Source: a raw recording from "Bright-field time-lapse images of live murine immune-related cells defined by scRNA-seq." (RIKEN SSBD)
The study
The depositors filmed single live mouse cells without labels, then isolated each with an automated cell picker and assigned its type by single-cell RNA sequencing. One set covers three cell lines (T cell, leukemia, hematopoietic progenitor), the other primary blood mononuclear cells.

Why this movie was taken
It is one of many recordings in a collection pairing bright-field movies with sequencing-defined types, and was not chosen for a particular event. It shows one cell of the hematopoietic progenitor line, imaged in a mixture of the three lines (inferred from the file name). No treatment or stimulus is recorded; medium, temperature and substrate are unknown. Greyscale transmitted light, Nikon Ti2-E, 20x objective, one focal plane; brightness is optical contrast and depends on focus, not a reporter. 30 frames, 1 min apart, 0 to 29 min. The 32 x 32 µm crop was enlarged 4x (0.08 µm per pixel as shown), with one fixed contrast and no frames dropped or averaged. The crop appears re-centred on the cell in each frame (inferred), so travel across the dish cannot be read.

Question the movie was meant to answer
What do the outline, surface and internal texture of a live cell of this type look like in bright field, and do they change over 29 min?

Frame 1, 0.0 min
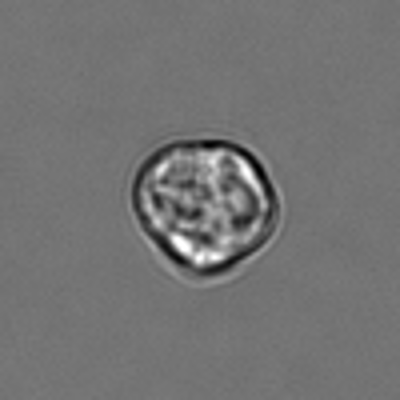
This is a single mouse hematopoietic progenitor-line cell, a blast-like cell that normally grows loosely attached or in suspension. In such cells a large nucleus typically fills much of the volume, leaving a limited rim of cytoplasm with mitochondria, vesicles and endoplasmic reticulum. Under the plasma membrane, an actomyosin cortex holds tension against internal pressure. An even cortex rounds the cell, while local weakening or actin assembly lets blebs or protrusions form. With no stimulus recorded, the movie probes how far this unperturbed balance shifts over 29 minutes, and whether the organelles rearrange.

The cell now looks intact and compact, about 11 µm across, with a continuous, sharply refracting edge and no blebs or extended pseudopods. Its cortex is not uniformly relaxed, however: the outline has flattened sides meeting at blunt corners, one drawn into a broad point, which suggests uneven tension, slight protrusion or weak adhesion. The interior is coarsely mottled, as expected of organelles and chromatin differing in refractive index. An oval region bordered by a dark arc near one side might be a nuclear lobe or a vacuole, but without a label the nucleus cannot be outlined. The bright patches under the membrane may be thin cytoplasm or simply refraction at the curved edge.

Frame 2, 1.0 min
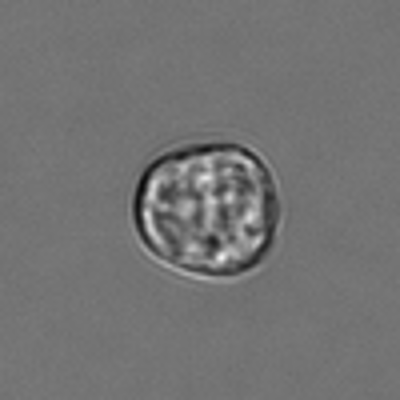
Within a minute the cell has taken in its broad point and become rounder, so that corner was a passing deformation rather than a fixed attachment or a stable pseudopod. The cell stays about the same width, which argues for redistribution of its contents rather than marked swelling or shrinkage. Probably cortical actomyosin pulled the corner in while tension evened out along the edge, though rolling of a loosely attached cell could also hide it. On one flank, a smooth grey crescent now separates the granular interior from the outer edge. It may be a shallow bleb or an organelle-poor rim of cytoplasm, and a fainter version was already there at the start.

The internal mottling has changed almost completely, and the oval region noted earlier can no longer be recognised, so it should not be treated as a nuclear landmark. Organelle movement probably contributes, but rotation or a small focus shift, suggested by the weaker edge contrast, could alter the whole pattern too.

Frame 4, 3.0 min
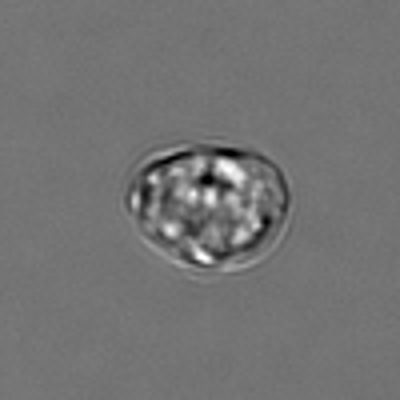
The cell is deforming its surface actively rather than settling into the rounded state seen a minute in. It stretches into an oval about 13 µm long and 10 µm across, with a similar projected area, so it is probably redistributing volume rather than swelling.

The change passes through an uneven stage at 2 min, when a low shoulder bulges from one flank beside a notch; by 3 min that outline has smoothed. Such brief bulges fit local cortical weakening followed by actomyosin retraction, although one-minute sampling cannot separate blebbing from actin-driven ruffling. A smoother, less granular cap now occupies one end, and a thin rim lies outside the granular interior along the adjoining flank. This favours organelle-poor cytoplasm pushed outward, but rolling could also bring it into view.

Coarser, higher-contrast interior patches may reflect regrouped organelles or a focus change. The elongation alone shows neither stable polarity nor division, and no cleavage furrow is visible.

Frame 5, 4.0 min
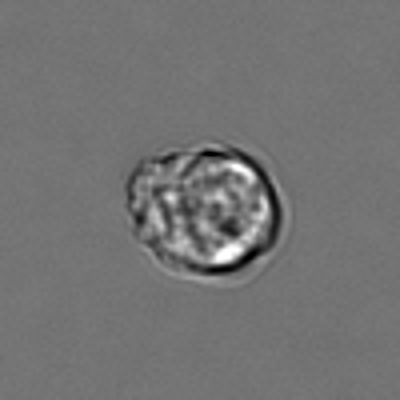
The cell has become asymmetric, with a rounded main body about 9 µm across and a smaller, irregular lobe at one end. The main body has a smooth, strongly refracting edge, as expected of a thick, taut region. The lobe has a crinkled, weaker edge and finer texture, which fits a thinner, ruffled or folded surface. Actin assembly or local cortical weakening probably lets cytoplasm move into the lobe while tension keeps the rest round.

The smooth cap seen a minute ago at the opposite end is no longer recognisable, so it was not a lasting leading edge. The cell may have drawn it in while reorganising its other end, or rolled it out of view; sharper fine detail also suggests some change in focal level.

An oblique dark line where lobe meets body could be a membrane fold or the margin of the nucleus. The one-sided, shallow indentation there and unequal parts do not establish a cleavage furrow.

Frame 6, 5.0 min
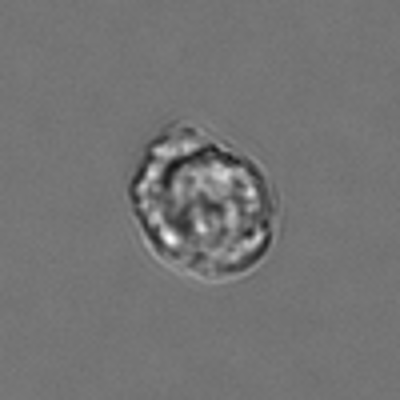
The cell has spread its end lobe into a crescent wrapped around one side of the rounded body, ending in a blunt peak. Since the whole cell is only slightly broader and the body is still about 9 µm across, cytoplasm has probably shifted around the body's flank rather than the cell swelling, though rotation could contribute.

The short oblique line of a minute ago is now a long, dark arc that runs into the cell's outer edge. That favours a real boundary between body and lobe over a small surface wrinkle. It could be the body's own margin with the lobe overlapping it, a remnant of cortex beneath displaced membrane, or the nuclear edge. The bright patches in the crescent suggest it is not purely a clear bleb.

The opposite edge has lost its heavy, smooth outline, so that flank may have thinned or moved relative to the focal plane. No paired furrow has formed, which still argues against division.

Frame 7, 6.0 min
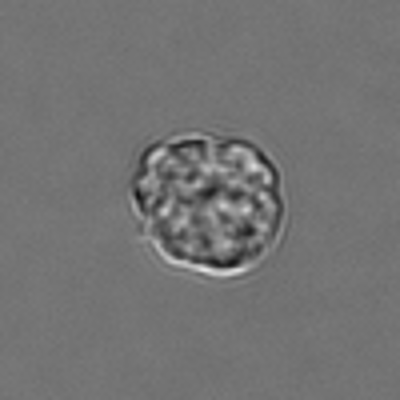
The cell has lost its two-part shape and is compact again, about 12 by 11 µm, with the blunt peak taken in. Cortical actomyosin probably drew the lobe back and returned its cytoplasm to the body, although rolling could have turned the lobe toward or away from the viewer.

The cell has not relaxed into a smooth sphere: several broad, shallow bulges meet at small notches, so the margin is scalloped. Such scalloping fits a cortex with uneven local tension, or low blebs and ruffles spread around the edge instead of one dominant lobe. The notches are scattered and shallow, so they are not evidence of a cleavage furrow.

The dark arc has vanished together with the lobe, and the granular texture now fills the cell almost evenly. That joint loss is expected if the arc was the body's margin where the lobe overlapped it, or a fold between the two. It argues against a lasting internal division, though a focus change, suggested by the altered edge contrast, could also hide a nuclear margin.

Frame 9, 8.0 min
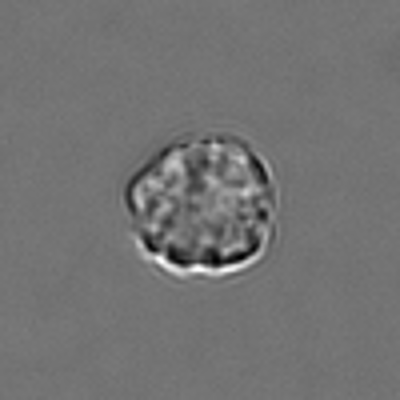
The cell keeps remodelling its margin while holding its overall size, so the compact form is not a resting state. At 7 min the scallops give way to long, nearly straight sides meeting at blunt corners, one of them pointed. By 8 min that point is gone, and the same side carries low bulges separated by a small notch, while a broad shoulder persists on a neighbouring flank. The cell still measures about 12 by 11 µm, which fits cortical tension being redistributed locally, with brief actin-driven ruffles or low blebs, better than swelling. Rolling could also present different facets.

A smooth rim and a small bright spot beside a notch appear only at 7 min. The spot may be a refractile vesicle or a membrane fold, but its brevity rules out a stable landmark. The central texture is now finer and weaker, with coarser patches nearer the margin. This could be the nucleus with organelles around it, but the stronger edge contrast on one side suggests that focus or tilt contributes.

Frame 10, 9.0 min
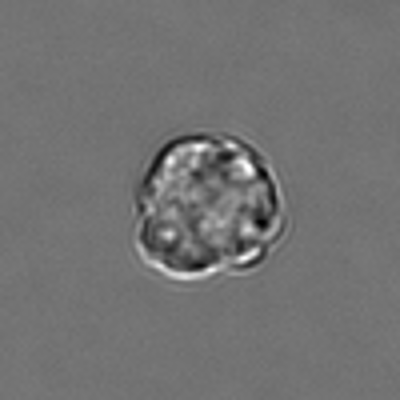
The cell has pushed out what looks like its clearest bleb so far: a smooth bulge about 3 µm wide and 1 to 1.5 µm high. A bright band at its base roughly continues the adjoining edge, which fits membrane lifting off a cortex still in place, or bulging through a weak patch, as cytosol enters. The bulge is so shallow that its bright and dark edge bands fill it, so its lack of visible granules does not show that organelles were left behind. A second thin crescent beside it, across a notch, suggests that cortical weakening spans this flank. The reversed edge contrast may mean these bulges are thin or lie at another height, so a ruffle or fold remains possible.

Elsewhere the cell has drawn in its broad shoulder and smoothed that side into an arc, while a rounded lobe bulges below a new notch. The cell is still about 12 µm across, consistent with local redistribution rather than swelling, though rolling could contribute. A bright spot ringed by darker material in that lobe may be a vesicle; one frame cannot establish whether it lasts.

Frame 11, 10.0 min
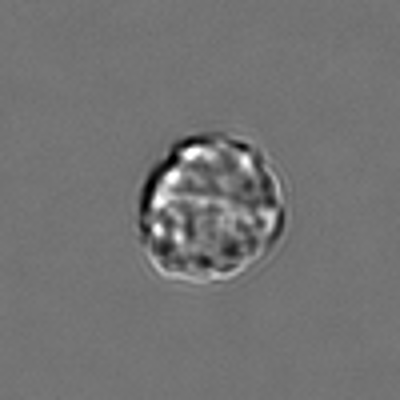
The cell has taken in its clearest bleb within a minute: the flank that carried the smooth bulge and its deep notch is now a nearly continuous, gently wavy edge. In other blebbing cells, actin reassembles under the detached membrane and myosin pulls it back over tens of seconds to a few minutes, so this speed fits retraction, though a folded ruffle or rolling could also explain the loss. A thin crescent remains on the neighbouring flank, so that side may not be fully evened out. The rounded lobe has also merged into the outline, while a shallow new notch marks the opposite shoulder. At about 11.5 µm across, the cell shows no clear swelling or shrinkage.

A faint, slightly curved line now crosses the middle. It could be a surface fold or a nuclear margin, but no paired furrow marks its ends, so it does not indicate division. Two bright spots now lie near the earlier ringed one, and neither can be matched to it.

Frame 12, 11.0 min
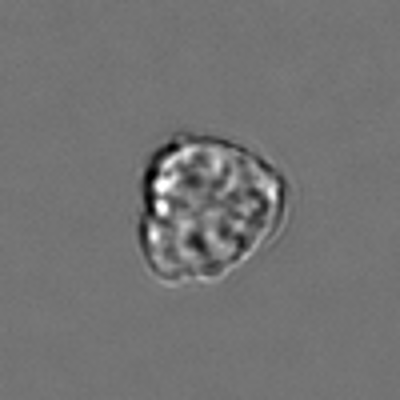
The cell has again given up its rounded outline, drawing one shoulder into a blunt corner between two long, nearly straight sides. On the opposite side it carries a low lobe about 4 µm across, set off by a notch on one flank and a shallower one at its base. Its overall span remains about 11.5 to 12 µm, so local cortical contraction, with ruffling or bulging between the contracted regions, explains this better than swelling. The notches border a small lobe rather than opposing each other across the cell's middle, so they do not suggest cytokinesis.

Below the corner, a smooth crescent about 1 µm wide lies outside the granular interior. It may be a shallow bleb or organelle-poor rim, or an overlapping membrane fold. A tiny bump on another shoulder could be a small bleb, but is near the limit of resolution.

The line across the middle has gone, favouring a passing fold over a lasting nuclear margin, though rolling or refocusing could hide either. Coarser mottling carries the same uncertainty.

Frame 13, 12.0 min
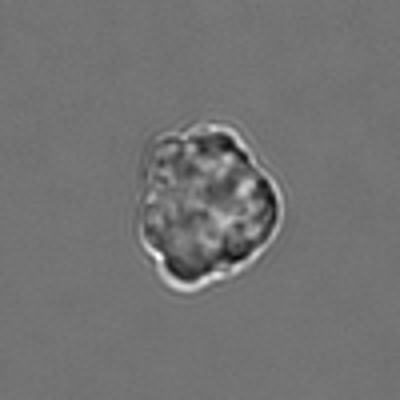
The cell is bulging in several places at once, trading its corner and straight sides for rounded lobes. The most distinct is a smooth, apparently granule-poor bulge about 4 µm wide, rising 1 to 1.5 µm from a sharp notch, roughly where the previous low lobe met its shallow basal notch. This suggests local cortical weakening with cytosol pushed outward, as in a bleb, though rolling could have shifted the old lobe around the edge. A second broad lobe has pushed out at the opposite end, while the sharp corner has become a rounded shoulder with a shallow hollow between them. The cell is now about 13 by 11 µm, so elongation explains this better than clear swelling, and the unpaired notches still do not indicate a cleavage furrow.

The edge contrast has reversed around much of the cell, so its height relative to focus has probably changed. A dark band inside the edge covers most of the bulge and could mask granules there, so organelles may not be excluded from it. The lost crescent, faint flank and softer interior likewise cannot be read as retraction, thinning or organelle movement.

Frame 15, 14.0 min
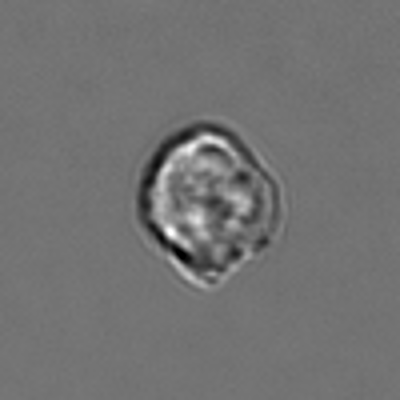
The cell has gathered its scattered bulges into a simpler, teardrop-like form, with one rounded side and one tapered end, still about 13 by 11 µm. The broad granule-poor bulge did not simply retract: by 13 min it was a squat, blunt corner, and by 14 min that end narrows to a point. Local cortical contraction on its flanks, with membrane drawn into a ruffle or fold at the tip, is probable; rolling could also turn the lobe edge-on. A notch that opened on a neighbouring flank at 13 min is gone a minute later, and that side is now a smooth arc, suggesting tension has evened out there.

The opposite flank carries a smooth rim about 1 µm wide outside the granular interior, perhaps organelle-poor cytoplasm or a shallow bleb. Edge contrast is again opposite on the rounded and tapered sides, so they probably lie at different heights; the coarser interior and short internal arc therefore cannot establish organelle regrouping or a nuclear margin. The single taper is not a division furrow.

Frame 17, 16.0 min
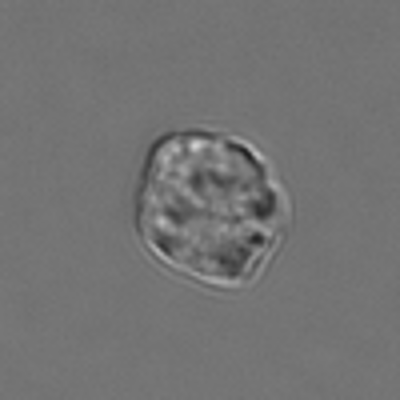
The cell first evens out its margin, then pushes cytoplasm or membrane outward again on one flank. By 15 min it has taken in the tapered tip and become a smooth oval, about 13 by 10 µm, with only a shallow step at the formerly pointed end. That rapid loss favours a passing ruffle or fold over a stable pseudopod. By 16 min the cell is broader and blunter, about 13 by 11.5 µm, so it has gained width rather than become round. A thin, pale crescent now lies outside the granular interior, and beyond a small notch sits a straight-sided, double-edged flap about 1 µm wide. The crescent resembles a shallow bleb, whereas the flap fits a thin actin-supported ruffle or folded membrane; rolling could have brought either into view.

The slightly larger outline may reflect flattening rather than swelling. The softer edge fits that, but also a focus change, which also limits reading the dark patches as organelle regrouping. A faint line across the middle has no paired furrow, so it does not indicate division.

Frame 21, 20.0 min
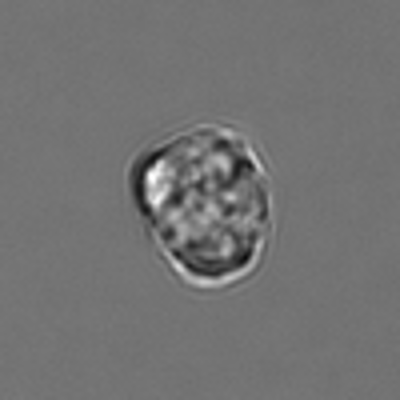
The cell has run another cycle of bulging and smoothing, this time with activity concentrated on one flank. By 17 min the flap was gone, favouring a passing ruffle or fold. The small notch beside it may have persisted: at 17 min only a faint dip, about 0.4 µm deep, remains there, but a clearer indentation lies in roughly the same place at 18 and 19 min. The margin next to it draws into a point at 18 min and swells into a rounded lobe about 4 µm wide at 19 min. A locally contracted band of cortex with a weaker neighbouring patch could do this. By 20 min the lobe and notch have merged into a smoother oval about 13 by 10.5 µm, with one blunt shoulder left on the other side, probably as cortical tension evened out, though rolling remains possible. The indentation never gained an opposing partner, so this was not cytokinesis.

At 19 min faint extra edges also suggest thin membrane at one end and an opposite flank; they too are gone. The bright patch inside a heavy dark arc lies under that shoulder and probably reflects refraction by a tilted or thickened edge, so it need not be a new organelle.

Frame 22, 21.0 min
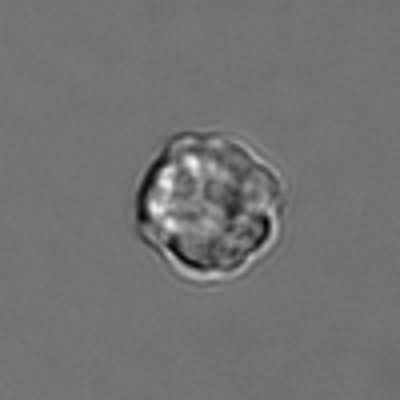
The cell has given up its smooth oval within a minute, shortening from about 13 to 12 µm and breaking its margin into several low lobes, much like the scalloped stage at 6 min. Cortical tension probably became uneven around the edge again, drawing in the long axis while weaker patches bulged or ruffled between contracted ones. The outline's area is similar or slightly smaller, so this is not swelling, though rolling could present a shorter profile.

The clearest notch separates two neighbouring lobes on one flank. The lobe below it contains fine granular texture right up to its edge, so organelles probably entered it and it is not a clear, newly formed bleb. The other notches are shallow and scattered, which again argues against a cleavage furrow.

The dark arc remains on the same side, but the bright patch inside it is now a row of spots. The pairing still fits refraction at a tilted edge, although vesicles or small folds could add the beading.

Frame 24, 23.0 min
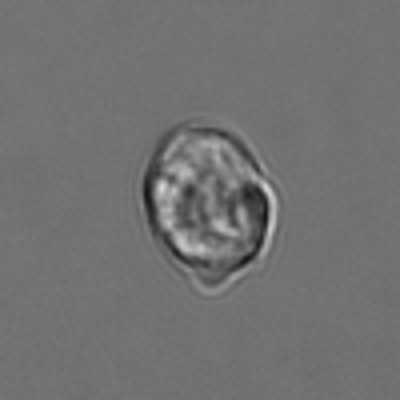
The cell evens out its scalloped margin, then bulges again at two sites. By 22 min it has drawn in the notches and lengthened into a smooth oval about 13 by 11 µm, repeating the rapid smoothing seen at 15 and 20 min. By 23 min it pushes out a smooth, granule-poor bulge about 3 µm wide and 1 to 1.5 µm high at one end. The dark margin of the body continues partway beneath the bulge, which fits a bleb lifting from, or through, a weak patch of cortex, although an actin ruffle or a rolled-in fold could look similar.

On one flank a broader, lower shoulder rises beyond a small notch, probably where cortical tension changes abruptly. The cell narrows slightly as it lengthens, favouring displaced cytoplasm over swelling, and the lone notch is not a cleavage furrow.

The beaded bright band persists inside the same flank, but new streaks in the interior may be folds, organelles or a focus change.

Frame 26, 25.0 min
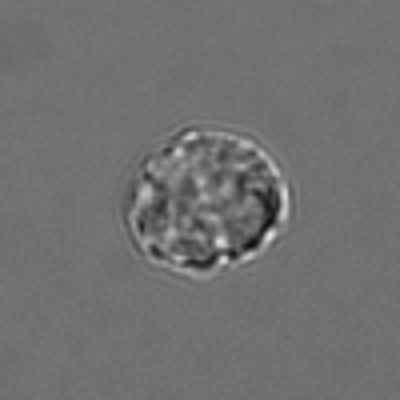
The cell takes back its end bleb within a minute and spreads its shape changes around the margin, trading the narrow oval for a broader, rounder form. By 24 min the bulge and the flank shoulder are gone, while a low lobe about 4 to 5 µm long swells on the opposite flank below a shallow step. That fits membrane retraction at one site and pressure released through weaker cortex at another, though rolling could swap the flanks.

By 25 min that lobe has merged into an outline about 13 by 12 µm. One side is finely crinkled, and a low bump sits beside a small notch with bright spots, perhaps a pinched membrane fold. The lone notch does not suggest division.

The softer edge and slightly larger outline could reflect flattening, fine ruffling or a change of height relative to focus, so swelling is not established. The beaded bright band seen from 21 to 23 min has vanished, which favours edge refraction over a lasting vesicle cluster.

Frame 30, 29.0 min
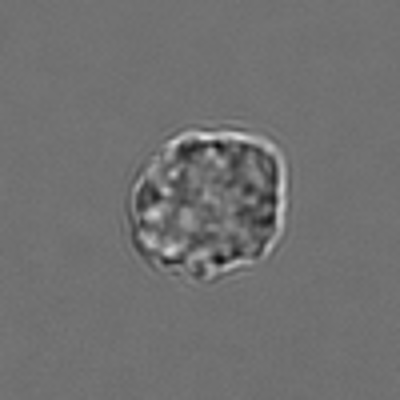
The cell ends the recording still reshaping, with bulges forming and resolving at several sites. At 26 min it draws into a blunt-cornered block with one crinkled flank. At 27 min a pale, weakly edged bulge about 4 µm wide and 1.4 µm high appears on the opposite flank, and a rounded shoulder rises elsewhere. By 28 min that flank carries a broader lobe containing bright patches, so organelles may have followed cytosol into a bleb, though rolling could have turned another lobe into view.

By 29 min most lobes have merged into long, straighter sides, probably as cortical tension redistributed. A knob about 2.5 µm wide remains, its dark centre and bright border fitting a small bleb or a folded ruffle. Notches at 28 min did not deepen into a furrow.

The cell does not return to its starting outline: from 26 to 29 min it covers about a tenth more area than in the first few minutes, ending near 13.5 by 11.5 µm. The edge is also brighter in these frames, and a change of height relative to focus can widen the apparent outline by this much, so flattening or slight swelling is possible but not established. Across 29 minutes the cell shows persistent surface remodelling without division or stable polarity; internal changes remain inseparable from rotation and focus.

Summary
This hematopoietic progenitor-line cell behaves like a small pressurised body whose shape depends on tension in the cortex. Probably, actomyosin contracts some regions while cytoplasm or actin-supported membrane pushes out elsewhere; neither actin nor myosin was labelled.

The cell began compact and about 11 µm across, then put out an irregular lobe at 4 min that became a crescent around the rounded body at 5 min. It was compact again at 6 min. Smooth bulges, probably blebs, appeared at 9, 12 and 23 min; those at 9 and 23 min were gone a minute later, whereas the 12 min bulge became a blunt corner and then a tapered tip. Between bouts the cell smoothed into an oval at 15 and 22 min, and into one with a blunt shoulder at 20 min. It ended at 29 min about 13.5 by 11.5 µm, with straighter sides and one small knob. No stable polarity or cleavage furrow appeared, and the cell showed no overt breakdown. Its outline covered about a tenth more area from 26 to 29 min than at the start, but the edge brightened too, so swelling, flattening and focus cannot be told apart. Rolling may have contributed to many changes.

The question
The movie answers the question partly. The outline and surface answer is clear for this cell: it is compact, about 11 to 14 µm long, and changes within a minute between rounded (1 min), lobed (4 to 5 min), cornered (11 min), oval (15 and 22 min) and knobbed (29 min) forms. Bulges and flaps are shallow, about 1 to 1.5 µm, apart from the larger early lobe.

The interior is mottled throughout and its pattern changes, but no nucleus or organelle can be identified or followed. The edge turns from mostly dark at 0 min to mostly bright at 29 min, with reversals between, and the mottling loses over a third of its contrast as the edge brightens. Height or focus therefore changed, and the strong early texture is not a dependable trait of the cell. Three other cells of this line, recorded the same way, kept a bright edge. Two of them also formed and lost lobes or points, one with far larger lobes than here, while the third stayed nearly round. A T-cell-line cell reshaped too, so the behaviour recurs but is not uniform within the line or specific to it.

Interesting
1. The cell repeatedly alternates bulging with smoothing (ovals at 15, 20 and 22 min). Cortical tension may build and release without settling. I am confident of the shape changes, but not of the mechanism or any regular rhythm. Imaging labelled F-actin and myosin every few seconds in 3D, with and without myosin or Arp2/3 inhibition, would separate blebs, ruffles and rolling.

2. An indentation lay in roughly the same place from 16 to 19 min, though barely visible at 17 min, while the neighbouring margin became a point and then a lobe. A locally contracted band beside weak cortex might favour repeated bulging there. Confidence is low; surface fiducials with labelled myosin and ezrin could test it.

3. Some bulges showed no granules (9 and 23 min), whereas lobes at 21 and 28 min contained texture or bright patches. Cytosol may enter first and organelles later, but the small bulges are only a few resolvable points high and no single bulge was seen filling. Confidence is very low; 3D imaging at higher magnification with membrane, cytosol and mitochondrial markers would test it.

